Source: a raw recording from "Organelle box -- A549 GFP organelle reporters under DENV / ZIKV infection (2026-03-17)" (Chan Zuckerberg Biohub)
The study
Live human A549 lung adenocarcinoma cells, each well carrying one GFP-tagged organelle marker, are imaged in 3D every 6 h on a spinning-disk confocal, in two uninfected wells, a dengue well and a Zika well.

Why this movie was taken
It is one of 9 dengue fields (well C5) for the G3BP1 marker, part of a systematic collection and not chosen for an event. Left: GFP-tagged G3BP1, a marker for stress granules, as a maximum projection that may not span the whole cell depth, reduced in size, gamma 0.7; the brightest parts can saturate. Right: label-free phase, one plane, reconstructed from brightfield. Five frames at 0, 6, 12, 18 and 24 h after the first; filming began a few hours after virus was added, exact delay and dose not given. 0.353 µm per pixel. No channel shows which cells are infected. Cells can move, divide or detach unseen between frames. Contrast is fixed; bleaching, drift and focus are uncorrected. Fields of one well may overlap and are not independent replicates.

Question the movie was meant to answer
Do the distribution of G3BP1 and the appearance of the cells change over 24 h in a dengue-exposed well, and if so, in which cells and when?

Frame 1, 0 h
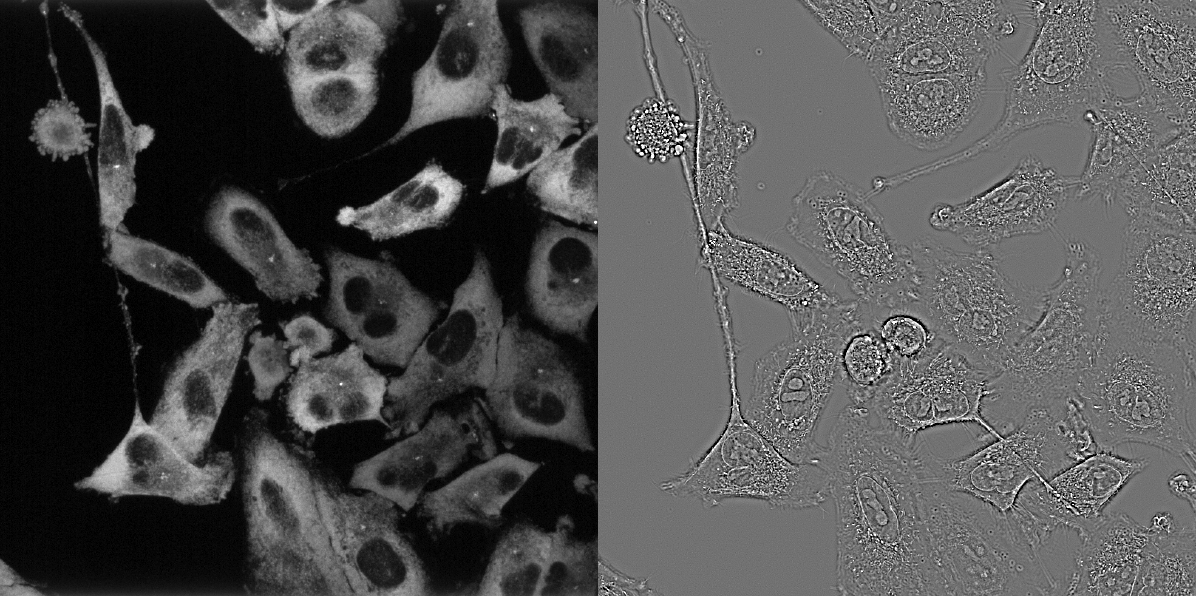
These A549 lung carcinoma cells carry GFP-tagged G3BP1, an RNA-binding protein that is normally dispersed through the cytoplasm. When stress blocks translation initiation, for example when PKR senses viral double-stranded RNA and phosphorylates eIF2α, ribosomes run off and the exposed mRNA drives G3BP1 to condense into stress granules. In other work, dengue, which replicates on ER membranes, often suppresses these granules, and its subgenomic RNA can bind G3BP1. The movie therefore asks whether exposed cells form granules, keep G3BP1 dispersed or relocate it, and whether they stay healthy.

For now, most cells look unstressed by this marker: G3BP1 fills the cytoplasm smoothly and is largely excluded from the nuclei, including both nuclei of a binucleate cell. Several cells hold one or a few tiny bright foci, often near the nucleus. These are too sparse for a typical stress-granule response and could be small condensates, tag aggregates or a centrosomal signal. Brightness varies between cells, probably through expression and cell thickness.

Most cells are spread, and some extend long processes. Two small rounded neighbours may be recent daughters or detaching cells, while a knobbly rounded cell beside a long process may be dying. With infection unmarked, none of this can yet be attributed to dengue.

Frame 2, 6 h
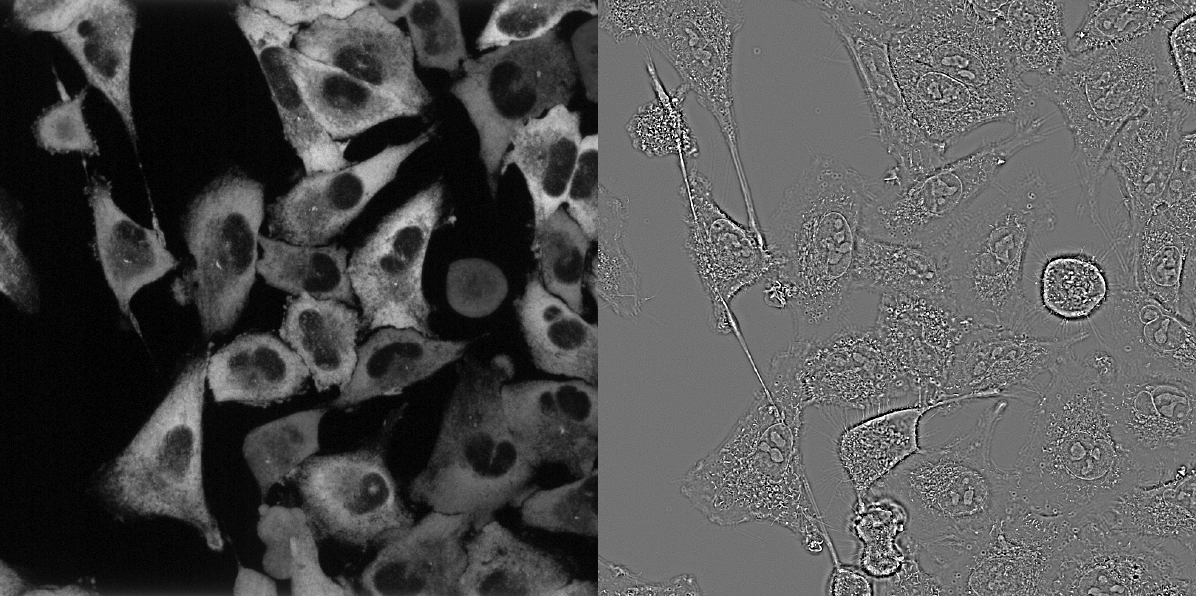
The cells remain motile and still show no stress-granule response. G3BP1 stays smoothly cytoplasmic and excluded from interphase nuclei, and the foci are still one or a few per cell, where a typical response would scatter many granules through the cytoplasm. Either translation is not strongly blocked, or granule assembly is being suppressed; these frames cannot separate the two, and a brief response between them would be missed.

The clearest new state is a smooth, round cell in which G3BP1 fills nearly the whole interior with no sharp nuclear void. It has probably entered mitosis, when nuclear envelope breakdown lets cytoplasmic protein mix in, although chromosomes are unlabelled and early detachment is possible. A rounded, two-lobed body lower down could be dividing or blebbing.

The earlier small rounded pair is gone from its place, where spread cells now lie; this fits daughters re-flattening, but identities are uncertain after such movement. A knobbly cell, probably the same one, persists and retains GFP, so it has not lysed.

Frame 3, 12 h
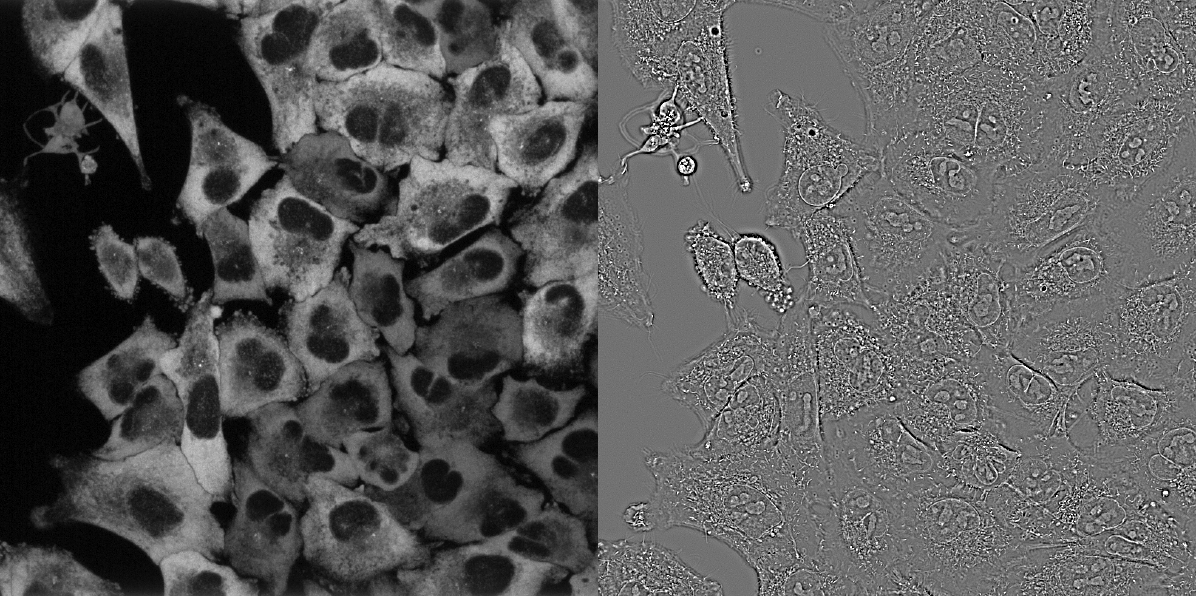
The population is closing into a more continuous sheet, and G3BP1 still shows no stress-granule response. Spread cells now occupy most of the gaps on the crowded side, probably through migration, spreading and some division. In most of them G3BP1 remains dispersed in the cytoplasm and excluded from nuclei. The sparse foci often sit in a slightly dimmer zone beside the nucleus, where organelles probably displace cytosol. This favours a centrosomal or other local structure over scattered stress granules, and the dim zone alone is not evidence of dengue replication.

The smooth round cell is gone and spread cells cover its site, which fits completed mitosis, though detachment is not excluded. A new pair of small, similar cells lies side by side at the open edge, probably recent daughters re-spreading, though blebbing on one leaves early distress possible.

The knobbly cell, if the same one, has shrunk into a branched remnant with round bodies, probably dying by apoptosis. One such death cannot be assigned to virus.

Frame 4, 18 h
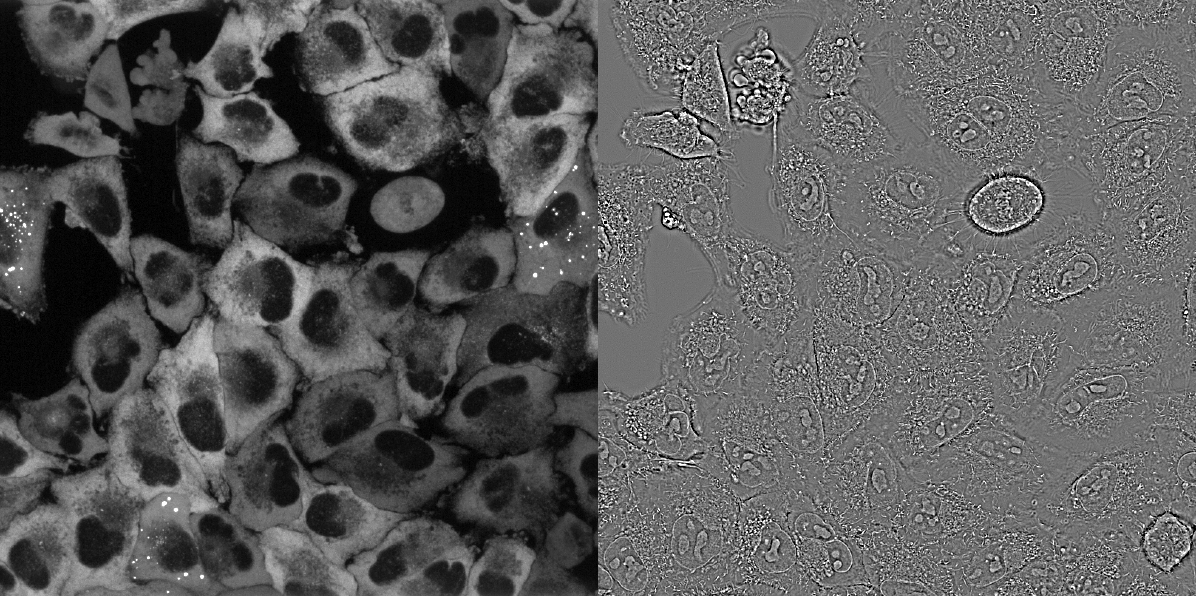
A few cells have now condensed G3BP1 into many bright, round foci, the first stress-granule-like response in this field. Three separate cells, all close to the field border, hold foci mostly about 1 µm and up to about 2 µm across, unlike the tiny juxtanuclear specks seen earlier. Most G3BP1 stays dispersed between them, so only a minor part has condensed. Smooth spread cells occupied the left and right sites at 12 h, so local onset is plausible, though identities are uncertain.

Many adjacent cells stay smooth, which argues for a cell-by-cell trigger. Viral RNA sensing is plausible: PKR would make stress granules, whereas in other work on A549 cells, double-stranded RNA activates RNase L, which forms small round G3BP1 bodies without PKR [PMC7008361]. Infection is unmarked, and an uninfected-well field also has one granule-filled cell at this time, so a lone responder is not specific to virus. A neighbour of the right-hand responder holds a cluster of fine specks beside its nucleus.

A smooth oval cell is probably in mitosis: G3BP1 fills it except for an irregular central patch, likely chromosomes, and retraction fibres anchor it. A wedge-shaped cell crossed by a dark bar may be a second, at metaphase. A lobed, blebbing cell beside it is probably dying, yet shows no granules, so death and granules are not visibly coupled here.

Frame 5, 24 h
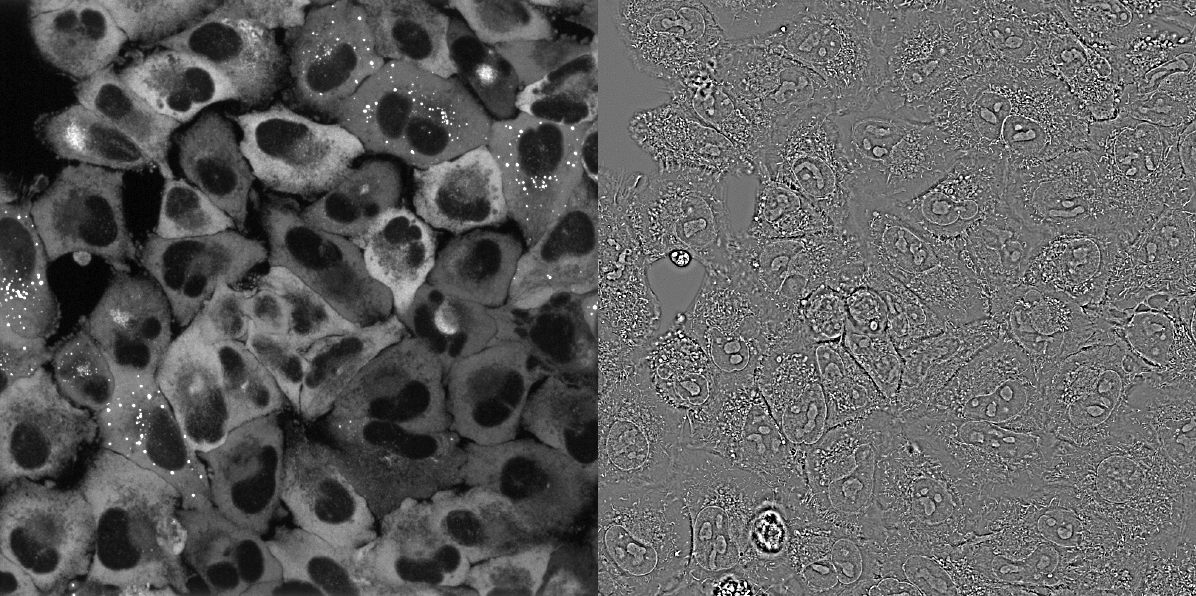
G3BP1 condensation has spread to more cells, and a second arrangement has become obvious. About six cells now hold scattered bright granules, against three at 18 h. One is a binucleate cell whose paired nuclei were probably in the same place, with smooth G3BP1, at 12 and 18 h, so at least some responders likely arose inside the field. The left-edge responder probably persists. On the right, the granules may be in a newly responding neighbour instead, and at the lower 18 h responder's site there is a rounded, probably dying body, so that cell may have died or moved. Many smooth neighbours still argue for a cell-by-cell trigger, such as viral RNA activating PKR or RNase L.

In several other cells, G3BP1 gathers into one compact juxtanuclear patch, sometimes cupped by an indented or lobed nucleus, with few scattered granules. Neither this nor granule-filled cells appear in two uninfected-well fields at the same time, which have only pinpoint specks. In other work G3BP1 colocalizes with dengue RNA [PMC4081823] and enters Zika replication complexes [PMC6613768], so the patch may mark where viral RNA gathers on perinuclear ER; an aggresome-like or centrosomal accumulation is also possible. The two patterns could be stages or outcomes of infection, but infection is unmarked.

Most cells remain spread in a nearly closed sheet, with only a few rounded, probably dying bodies. The oval mitotic cell is gone, consistent with completed division.

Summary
G3BP1 is normally dispersed through the cytoplasm and condenses with untranslated mRNA into stress granules when translation initiation stalls, for example after PKR senses viral RNA. From 0 to 12 h, these A549 cells kept G3BP1 mostly smooth and outside the nuclei, with only sparse tiny foci, while cell cover rose from roughly half to over three quarters of the field. Smooth round or oval cells at 6 and 18 h, filled with G3BP1, were probably in mitosis. At 18 h, three separate cells contained many bright round granules, mostly about 1 µm across, against a dispersed background, so only a minor part of their G3BP1 had condensed. By 24 h about six cells had granules, and several others held one compact patch beside the nucleus. Most cells still kept G3BP1 dispersed. The sheet nearly closed despite a few probable deaths, so granule formation came without widespread cell loss. Viral RNA sensing in individual infected cells, through PKR or RNase L, could explain this mosaic, but the movie does not show the trigger.

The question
Partly answered. G3BP1 distribution does change, late and in a minority of cells: granule-filled cells are absent at 0, 6 and 12 h, appear as three cells at 18 h and about six at 24 h, when juxtanuclear patches also become obvious. One binucleate responder at 24 h was probably present and smooth at 12 and 18 h, which supports a local onset. Two other fields of this dengue well also gain granules and patches at 18 to 24 h. Two uninfected-well fields keep G3BP1 smooth with pinpoint specks, apart from one granule-filled cell at 18 h, and have none at 24 h. This favours a link to virus exposure, but with one dengue well it is not proof. The appearance of the cells changes mainly through crowding and spreading, also seen in the uninfected fields, and phase shows no clear virus-specific damage. The movie cannot say whether responders are infected, or whether smooth cells are uninfected or suppressing granules. That needs an infection marker and replicate wells.

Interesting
1. Granule-bearing cells at 24 h fall mostly into two loose groups of neighbours on opposite sides of the field. This could reflect local viral spread, sister cells or chance. Confidence is low with so few cells. Spatial statistics across independent wells, more frequent imaging and dengue RNA or NS3 staining would test it.

2. The scattered granules and the single juxtanuclear patch are largely found in different cells at 24 h. I am fairly sure the patterns differ, and unsure of their identity. The granules may be stress granules, which dengue suppressed in other work [PMC5225315], or RNase L-dependent bodies, which are small, round, contain G3BP1 and form in A549 cells without PKR [PMC7008361]; dengue-infected A549 cells often activate RNase L [PMC8177694]. The patch could be replication-associated, aggresomal or centrosomal G3BP1. PKR and RNase L knockouts, TIA1, eIF3, dsRNA, vimentin and pericentrin staining, plus cycloheximide to dissolve true stress granules, would separate these.

3. Many cells have lobed or paired nuclei, from the early frames onward. The uninfected fields show them too, from their first frame, so this is probably tumour-line instability or failed cytokinesis rather than a late viral effect; some indentations may come from perinuclear organelles. Confidence is fairly high that virus is not required. Comparing DNA-stained nuclei with parental A549 cells and filming divisions would test the cause.

